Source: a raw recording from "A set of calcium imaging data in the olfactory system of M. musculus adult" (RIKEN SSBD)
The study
In vivo two-photon GCaMP imaging of the adult mouse olfactory system, from sensory neurons to mitral/tufted (M/T) cells. The collection was made to compare activity during nasal airflow (natural breathing, artificial sniffing or continuous flow) and during odors at several dilutions.

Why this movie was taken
It is one odor recording of many, from a living, tracheotomized mouse under artificial sniffing (one cycle per 0.6 s, inferred). GCaMP3, brighter when calcium rises, is in M/T cells (dendrites in glomeruli, inferred). The odor is butyric acid, 1:100 (from the file name). Both panels show the same 509 x 509 µm field, 1.99 µm per pixel. Left: lightly smoothed fluorescence, fixed contrast. Right: dF/F against the mean of 48-53 s, 4 µm blur: black no change, red +30%, yellow +80%, white +150% or more, blue -25%, cyan -50%. 88 frames, 0.429 s apart (3-frame running mean), cover 39.9-77.3 s of an 81 s recording. Stimulus times are not recorded; onset near 55 s is inferred from other sampled trials. No motion or bleaching correction; sniffs are not resolved, and flicker or banding may be aliasing.

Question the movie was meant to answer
Does M/T cell calcium change around odor presentation and, if so, where, when and in which direction?

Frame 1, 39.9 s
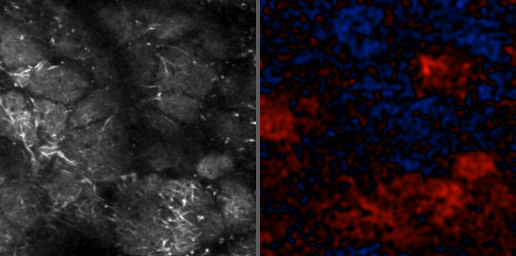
The mouse olfactory bulb is seen here at its input layer, where glomeruli appear as rounded patches of neuropil crossed by bright processes, probably the tufts and dendrites of mitral/tufted (M/T) cells carrying GCaMP3. From other work, each glomerulus collects axons from sensory neurons expressing one odorant receptor. These axons release glutamate onto M/T dendrites, while periglomerular and other local interneurons shape or suppress the response. M/T cells then carry the output to olfactory cortex. Butyric acid should therefore engage a particular subset of glomeruli, raising calcium in some and perhaps lowering it in others.

The odor has probably not arrived, yet the M/T network is not uniform. Calcium is modestly higher than in the later reference period in a few glomerulus-sized domains: a compact, isolated glomerulus, the large dendrite-rich area beside it, and two more distant patches. Much of the remaining neuropil sits near or slightly below reference. Because the differences partly follow glomerular outlines, they probably reflect ongoing activity that differs between glomeruli, perhaps driven by artificial sniffing, since airflow alone can excite some sensory neurons. Slow focal drift or bleaching could contribute, and one frame cannot separate these, so the baseline itself must be watched before crediting changes to odor.

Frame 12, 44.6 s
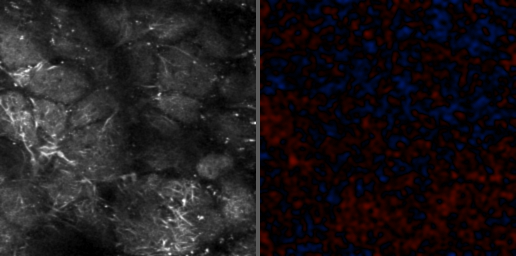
The M/T network is still in its pre-odor state, with baseline calcium that fluctuates weakly rather than making a sustained response. M/T dendrites in the isolated glomerulus and the adjoining dendrite-rich area wax and wane roughly together: elevated at 39.9 s, weaker by 40.8 s, then modestly up again near 41.6 and 42.9 s. By 44.6 s both are close to reference. The patch in the more distant glomerulus seen at 39.9 s fades without recurring, while the glomerulus at the field edge keeps pulsing, as strongly at 41.2 s (about +13%) as at 39.9 s.

Bleaching or steady drift alone would not produce these repeated rises. Their spacing of about 1.5 s is what 0.6 s sniffs would give when sampled every 0.429 s, so they are probably aliased sniff-driven activity, with airflow exciting sensory neurons that drive certain M/T cells. In other work, nasal airflow contributes to the resting activity of glomeruli and does so unevenly (PMC13116878). Movement locked to breathing could look similar, but the distant glomerulus lacks the rhythm. A credible odor response must exceed and outlast these swings.

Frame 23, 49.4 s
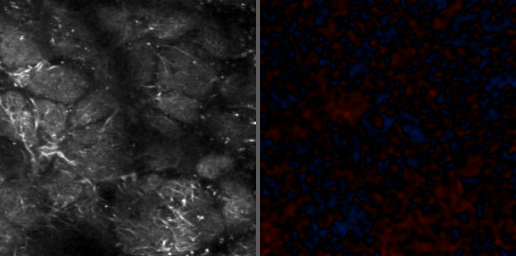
The M/T network is still at rest, with brief, local calcium fluctuations and no sustained response. The sniff-rate rhythm continues: the isolated glomerulus, the dendrite-rich area and the field-edge glomerulus still swing by a few percent about every 1.5 s, keeping their earlier timing. The frame averaging shrinks a rhythm this fast to about a fifth, so the real swings are probably larger. At 45.5 s two neighbouring glomeruli, both crossed by bright dendrites, rise together within their own outlines, as does a patch near the opposite edge of the field; all have largely faded by 46.3 s. M/T dendrites in one glomerulus share excitatory input and are electrically coupled, so glomerulus-shaped rises probably reflect real shared activity, either spontaneous or airflow-driven.

The dip at 46.8 s spans the dendrite-rich area, the isolated glomerulus and the neuropil between them, then mostly recovers by 47.6 s. It falls at a trough of the rhythm, so these airflow-sensitive areas are probably losing drive in the same part of the sniff; a brief diffuse inhibition is possible but not needed.

The calm at 49.4 s is partly built in, since this frame belongs to the reference period.

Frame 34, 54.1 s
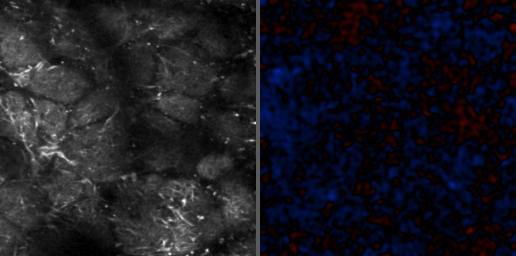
The M/T network stays in its resting state, with no sustained odor response yet. Calcium in individual glomeruli drifts a few percent above and below reference: the elongated glomerulus above the thick dendrites is slightly raised at 49.4 s and slightly low by 51.9 s, the dendrite-rich glomerulus at the field edge rises at 50.2 s and falls by 51.1 s, and the isolated glomerulus rises briefly at 51.9 s. Much of this is still the sniff-rate rhythm, which explains most of the fluctuation in the isolated, field-edge and dendrite-rich areas. Their peaks look staggered mainly because the scan reaches different rows at different times; the stagger grows steadily along the scan, so these glomeruli are probably driven in the same part of the sniff. The elongated glomerulus does not follow the rhythm, and its slow drift could be spontaneous input or noise.

By 54.1 s, weak dimming is more widespread and clearest across several adjoining glomeruli beside the thick dendrites. Early inhibition by local interneurons could do this, but the dip is only about 5%, crosses glomerular borders, and similar dips occurred earlier. Drift or loss of tonic excitation fit as well. Only persistence, or a rise in selected glomeruli, would link it to odor.

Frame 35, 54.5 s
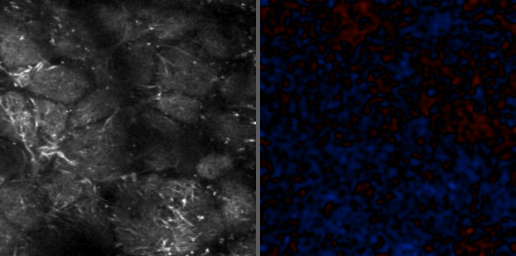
The M/T network still shows no clear odor response. The dimming across the adjoining glomeruli beside the thick dendrites has partly lifted within 0.4 s, while weak dimming now spreads more evenly through the lower half of the field, including neuropil around the isolated glomerulus. Sustained inhibition of those first glomeruli by local interneurons is therefore less likely. A dip that shifts across glomerular borders fits movement or sniff aliasing better, although brief, diffuse inhibition remains possible.

Two weak rises go the other way. Calcium stays slightly above reference in neuropil at the upper field edge, and the patch beside the oval glomerulus with bright dendrites becomes a little broader. These could be M/T tufts beginning to receive sensory input, but both were already present at 54.1 s and remain within the size of earlier fluctuations. Because the running mean makes neighbouring frames share data, their persistence over one step is weak evidence. Continued growth confined to a glomerulus would be more convincing.

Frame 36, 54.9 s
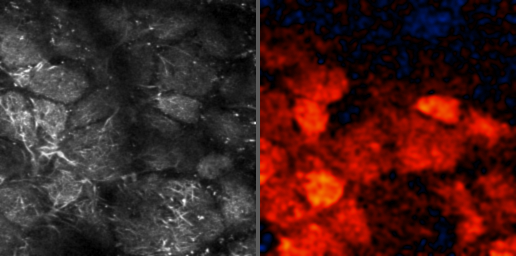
The M/T network has now switched from weak fluctuation to a strong response, very probably the arrival of butyric acid. Within one frame, calcium rises by roughly 45% in a small round glomerulus below the thick dendrites and by 30-40% in a second glomerulus above them and in the oval one across the field, well beyond any baseline swing. These rises fill glomerular outlines and the same glomeruli brighten in the fluorescence, so movement is a poor explanation. Sensory neurons probably release glutamate there, depolarizing M/T tufts and letting calcium in.

Weaker rises spread through many neighbours, probably because 1:100 odor recruits many receptor types, though out-of-focus signal may add. Recruitment is still selective: much of the large dendrite-rich area, the isolated glomerulus and the elongated glomerulus barely change. Glomeruli and neuropil toward the upper edge are also silent, but the scan reaches them first in each frame, so they may simply have been sampled before the odor acted, and their slight dimming is too weak to call inhibition.

The upper-edge rise at 54.5 s has faded, so it was probably not early odor input. Because each frame averages its neighbours, the true onset probably lies between 54.9 and 55.4 s.

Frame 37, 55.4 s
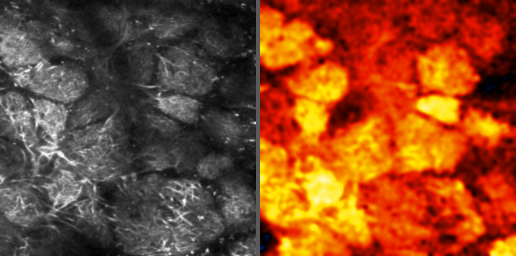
The M/T response is growing fast and recruiting more glomeruli. Calcium roughly doubles its rise in the earliest responders, to about +100% or more in the small round glomerulus and slightly less in the oval one. Much of this apparent doubling is the frame averaging: with it undone, these glomeruli reach most of their peak within about one frame, as expected if butyric acid arrives abruptly with a sniff. The large glomerulus bordering the oval one goes from near reference to about +55-60% within its own outline, and a cluster near the opposite edge follows. The large glomerulus's lag, under half a second, is probably real, because other glomeruli scanned at the same moment had already begun to rise. Its receptors may bind the odor more weakly, so its sensory neurons fire later, or local circuits may delay its M/T cells; in other work onset latency is set by the glomerulus and spans about 150 ms (PMC6397951). The cluster is scanned earlier in each frame, so its lag may only be apparent.

The dendrite-rich area, nearly silent at 54.9 s, now rises about 30-40%, so it was late or weakly driven rather than excluded. The isolated glomerulus (about +12%) and a few neuropil pockets stay near reference. The upper dimming has reversed, arguing against sustained inhibition there, though out-of-focus signal could mask it.

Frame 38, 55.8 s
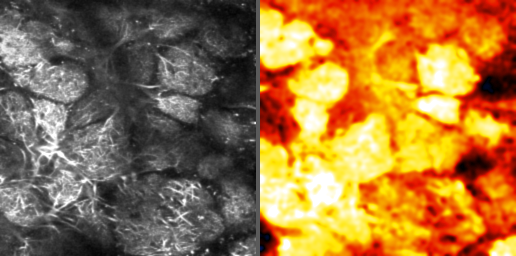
The M/T response is still climbing. The small round glomerulus reaches about +150%, near the display ceiling, and the cluster near the opposite edge exceeds +100%. The large glomerulus bordering the oval one rises from about +60% to well over +100%, nearly catching up. It was therefore delayed rather than weakly driven, perhaps by slower sensory input or local circuits.

Calcium also rises along thin processes outside glomeruli, including one running toward that large glomerulus. These are probably M/T dendrites carrying depolarization or spikes, so the signal is not confined to tufts.

Selectivity sharpens too. The isolated glomerulus slips from about +12% to +7% while its surroundings brighten, so out-of-focus light cannot explain the whole response. The field-edge glomerulus beside the thick dendrites also slips, from about +25% to +20%, as its neighbours roughly double. Both got a brief initial rise, so interneuron-mediated inhibition or a fading of their sensory drive is more likely than input that never came. The elongated glomerulus above the thick dendrites, only about +14% at 55.4 s, is now near +40%, still far behind its neighbours.

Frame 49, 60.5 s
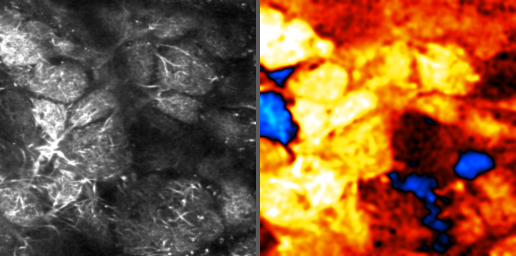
The M/T network has passed its peak, near 56.2 s, and odor now drives activity in both directions. The isolated glomerulus falls below reference by 56.7 s and settles about 25% down, and the glomerulus at the field edge beside the thick dendrites falls further, to about -33%. Both darken within their own outlines while their neighbours stay active, so movement or bleaching cannot explain it. Both were also among the glomeruli with the strongest sniff-rate rhythm before the odor, and in the field-edge one that rhythm is gone by 58.8-60.5 s, so odor probably removes their airflow-linked tonic drive. Periglomerular and short-axon cells recruited by active glomeruli could inhibit these M/T cells directly, but elsewhere suppressed M/T calcium nearly always came with reduced glutamate input (PMC8059884).

Other glomeruli follow different courses. The one between the isolated glomerulus and the thick dendrites drops from about +80% to near +10% by 57.5 s, as if excitation were cut short by adaptation or delayed inhibition. The oval glomerulus also fades early, to about +60%, and parts of the dendrite-rich area gradually sink below reference. In contrast, the elongated glomerulus above the thick dendrites, weak at 55.8 s, levels off near the display ceiling only around 57-59 s, and several strong responders decline slowly.

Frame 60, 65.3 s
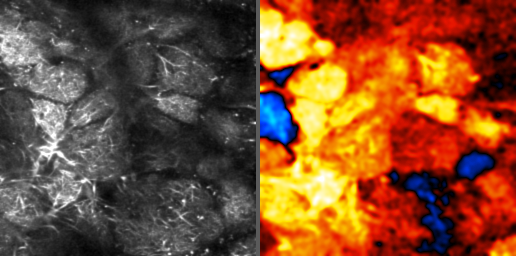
The M/T network is moving into a late phase in which excitation and suppression both relax, but not in step. The elongated glomerulus above the thick dendrites falls from about +120-125% to +75-80%, and the large glomerulus bordering the oval one falls by about a third, most slowly along its main dendrites. Sensory adaptation, inhibitory feedback or fading odor could each cause this.

Meanwhile the oval glomerulus climbs again, from about +65% to +80%, and the one between the isolated glomerulus and the thick dendrites rises steadily from under +10% to about +25%. Neither bleaching nor a simple loss of odor explains these opposite courses. Their sensory input may be recovering from early adaptation, or local interneurons may be releasing their hold as strong responders weaken.

The sniff-rate rhythm has changed hands. It is now clear in excited glomeruli that lacked it before the odor, such as the small, oval, large and elongated ones, so odor is probably being delivered sniff by sniff. The oval and elongated glomeruli, scanned at almost the same moment, pulse in roughly opposite phase, so their M/T cells probably fire at different times in the sniff.

The isolated glomerulus recovers slightly, to about -15%, and the suppressed strip in the dendrite-rich area breaks up. The glomerulus at the field edge stays near -34% without the rhythm, so its loss of drive, or inhibition, is longer-lasting.

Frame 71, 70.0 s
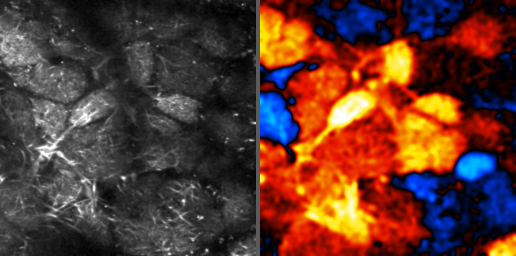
The M/T network abruptly reorganizes between 67.0 and 67.4 s, probably because butyric acid has been switched off. No stimulus time confirms this, but two other trials of the same field switch in the same way about 12 s after their own onset. Many odor-driven glomeruli lose calcium together: the large one bordering the oval glomerulus falls from about +55% to near reference by 68.3 s, and its dendrites dim too, as expected if sensory drive stops.

Other M/T cells show off-responses. The elongated glomerulus jumps from about +75% to about +140%, near the display ceiling, along with the dendrite joining it to the thick dendrites, while a narrow glomerulus beside the large one reaches about +100%; both then begin to decline. The oval glomerulus dips to about +30%, then rebounds to +75%, while the one below it dips briefly to about +10% and climbs to about +65%. Release from interneuron inhibition, with rebound firing, could explain these rises, as could sensory off-responses. Such opposite, staggered courses are hard to explain by movement.

Suppression outlasts and outgrows the presumed odor. The isolated glomerulus reverses its slight recovery and deepens to about -40%. A glomerulus at the edge beyond it swings from about +20% to -20%, and two patches at the upper edge sink to about -10%. Inhibition or lost tonic drive probably persists there.

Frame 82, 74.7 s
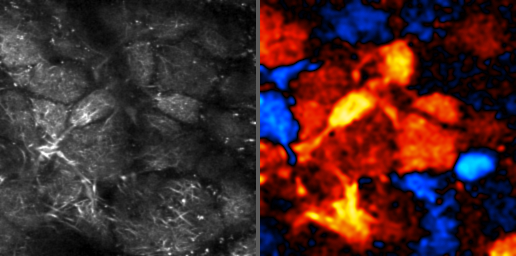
The M/T network is relaxing after the off-responses, with no new recruitment, but activity persists well past the presumed end of odor. Calcium falls smoothly in the elongated glomerulus from about +120-130% to +80-90%, and by nearly half in the oval one and its neighbour below; the narrow glomerulus declines less. The large glomerulus lost its signal within about a second at 67.4-68.3 s, so slow GCaMP3 kinetics alone cannot explain these multi-second tails. The oval glomerulus, its neighbour and the elongated one still carry the sniff-rate rhythm, while the large one has lost it, so lingering odor or airflow input probably drives the tails more than self-sustained M/T firing does.

Below the thick dendrites, the small round glomerulus falls from about +50% to +15%, while the dendrite bundle beneath it eases only from about +100% to near +80%. Those dendrites may belong to other, still active M/T cells, or clear calcium more slowly.

The isolated glomerulus (about -43%) and the one at the field edge (about -30%) remain suppressed almost unchanged, and the isolated one shows no rhythm, while the dim glomerulus at the edge beyond it partly recovers. The large glomerulus returns to reference and stays there, so lasting inhibition or reduced tonic drive in the suppressed glomeruli fits better than field-wide bleaching.

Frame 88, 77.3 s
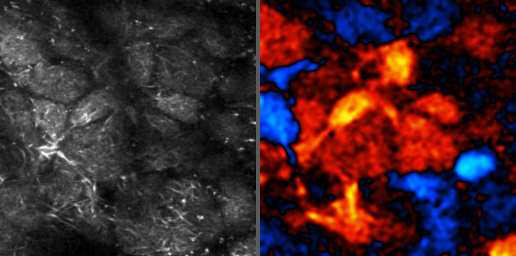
The M/T network keeps relaxing slowly without returning to its pre-odor state. Calcium eases from roughly +85% to +60-70% in the elongated glomerulus, and more slightly in the oval and narrow ones, so continued firing driven by lingering odor or airflow input probably still feeds these cells. The dendrite bundle below the thick dendrites falls further, to about +55%, but nearly half of that drop comes in the last frame, when surrounding neuropil dims too. This border-crossing step resembles the earlier sniff-rate dips.

Suppression is at least as durable. The isolated glomerulus stays near -42% and the field-edge one near -30%, while the partial recovery of the area beside the isolated one does not continue. The two patches at the upper edge stay about 10% below reference, with one deepening only slightly after a partial recovery, perhaps through lasting inhibition or lost tonic drive, although focal drift could contribute.

M/T calcium therefore changed in both directions after the presumed odor onset, with glomerulus-specific timing and aftereffects; whether it fully recovers is not shown.

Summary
In the olfactory bulb, sensory neurons expressing the same receptor converge on shared glomeruli and excite M/T dendrites, while local interneurons shape the output. From 39.9 to 54.5 s, M/T calcium fluctuated weakly; in the isolated, field-edge and dendrite-rich areas this was mostly a sniff-rate rhythm, probably airflow-driven. At 54.9 s, presumably as butyric acid arrived, calcium rose abruptly in several glomeruli, then in others within about a second. The response peaked near 56.2 s; by 56.7 s the isolated glomerulus had fallen below reference and the field-edge one further. By 65.3 s, excitation was declining in some glomeruli while the oval one had partly risen again. At 67.0-67.4 s, probably odor offset, many responders lost calcium, but the elongated, narrow and oval glomeruli rose or rebounded. These after-responses decayed slowly, and at 77.3 s two glomeruli remained about 30 and 42% below reference. Probably, receptor input set which glomeruli were excited, while changes in sensory drive and local inhibition set timing and suppression.

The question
Yes: M/T calcium changes strongly, in both directions. Excitation is widespread but uneven, starting at 54.9 s and reaching about +150% in the small round glomerulus by 55.8 s. Suppression is restricted, clearest in the isolated and field-edge glomeruli from about 56.7 s to the end. A second reorganization follows at 67.0-67.4 s. Frames at 54.1, 55.4, 65.3 and 77.3 s show the sequence. Two other butyric-acid trials of the same field repeat the excitation map and both switches about 12 s apart, with one trial a frame later at each, which ties the changes to odor firmly although stimulus times are inferred and no blank was available. Suppression repeats less well: during odor the isolated glomerulus rises in both other trials, where its resting fluorescence was about half or less. The movie cannot separate inhibition from lost tonic drive, though elsewhere suppressed M/T calcium nearly always came with reduced glutamate input (PMC8059884).

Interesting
1. The elongated glomerulus lags its neighbours at 55.4 s, then surges to about +140% after 67.4 s along with its connected dendrite. During odor it pulses at the sniff rate in roughly opposite phase to the oval glomerulus, in all three trials. Early inhibition followed by rebound could explain its timing, as could late sensory input and sensory off-responses. The timing is convincing, the mechanism uncertain. Image sensory terminals and M/T cells together with a faster scan, vary odor duration, and block GABA receptors locally.

2. The isolated glomerulus starts this trial bright and rhythmic, but its fluorescence ends at nearly the same low level in all three trials. Its suppression here may therefore be odor ending a high tonic, airflow-linked state; the field-edge glomerulus behaves similarly. Delayed lateral inhibition remains possible. Confidence in suppression is high, in cause low, and the trial order is only assumed from file numbers. Record longer, with and without airflow, while silencing periglomerular or short-axon cells.

3. After 67.4 s, the dendrite bundle beneath the small round glomerulus stays active while that glomerulus quiets, as in the other two trials. The bundle may belong to other M/T cells, or clear calcium differently. Confidence is moderate; sparse labelling and z-stacks could trace its parent cells.

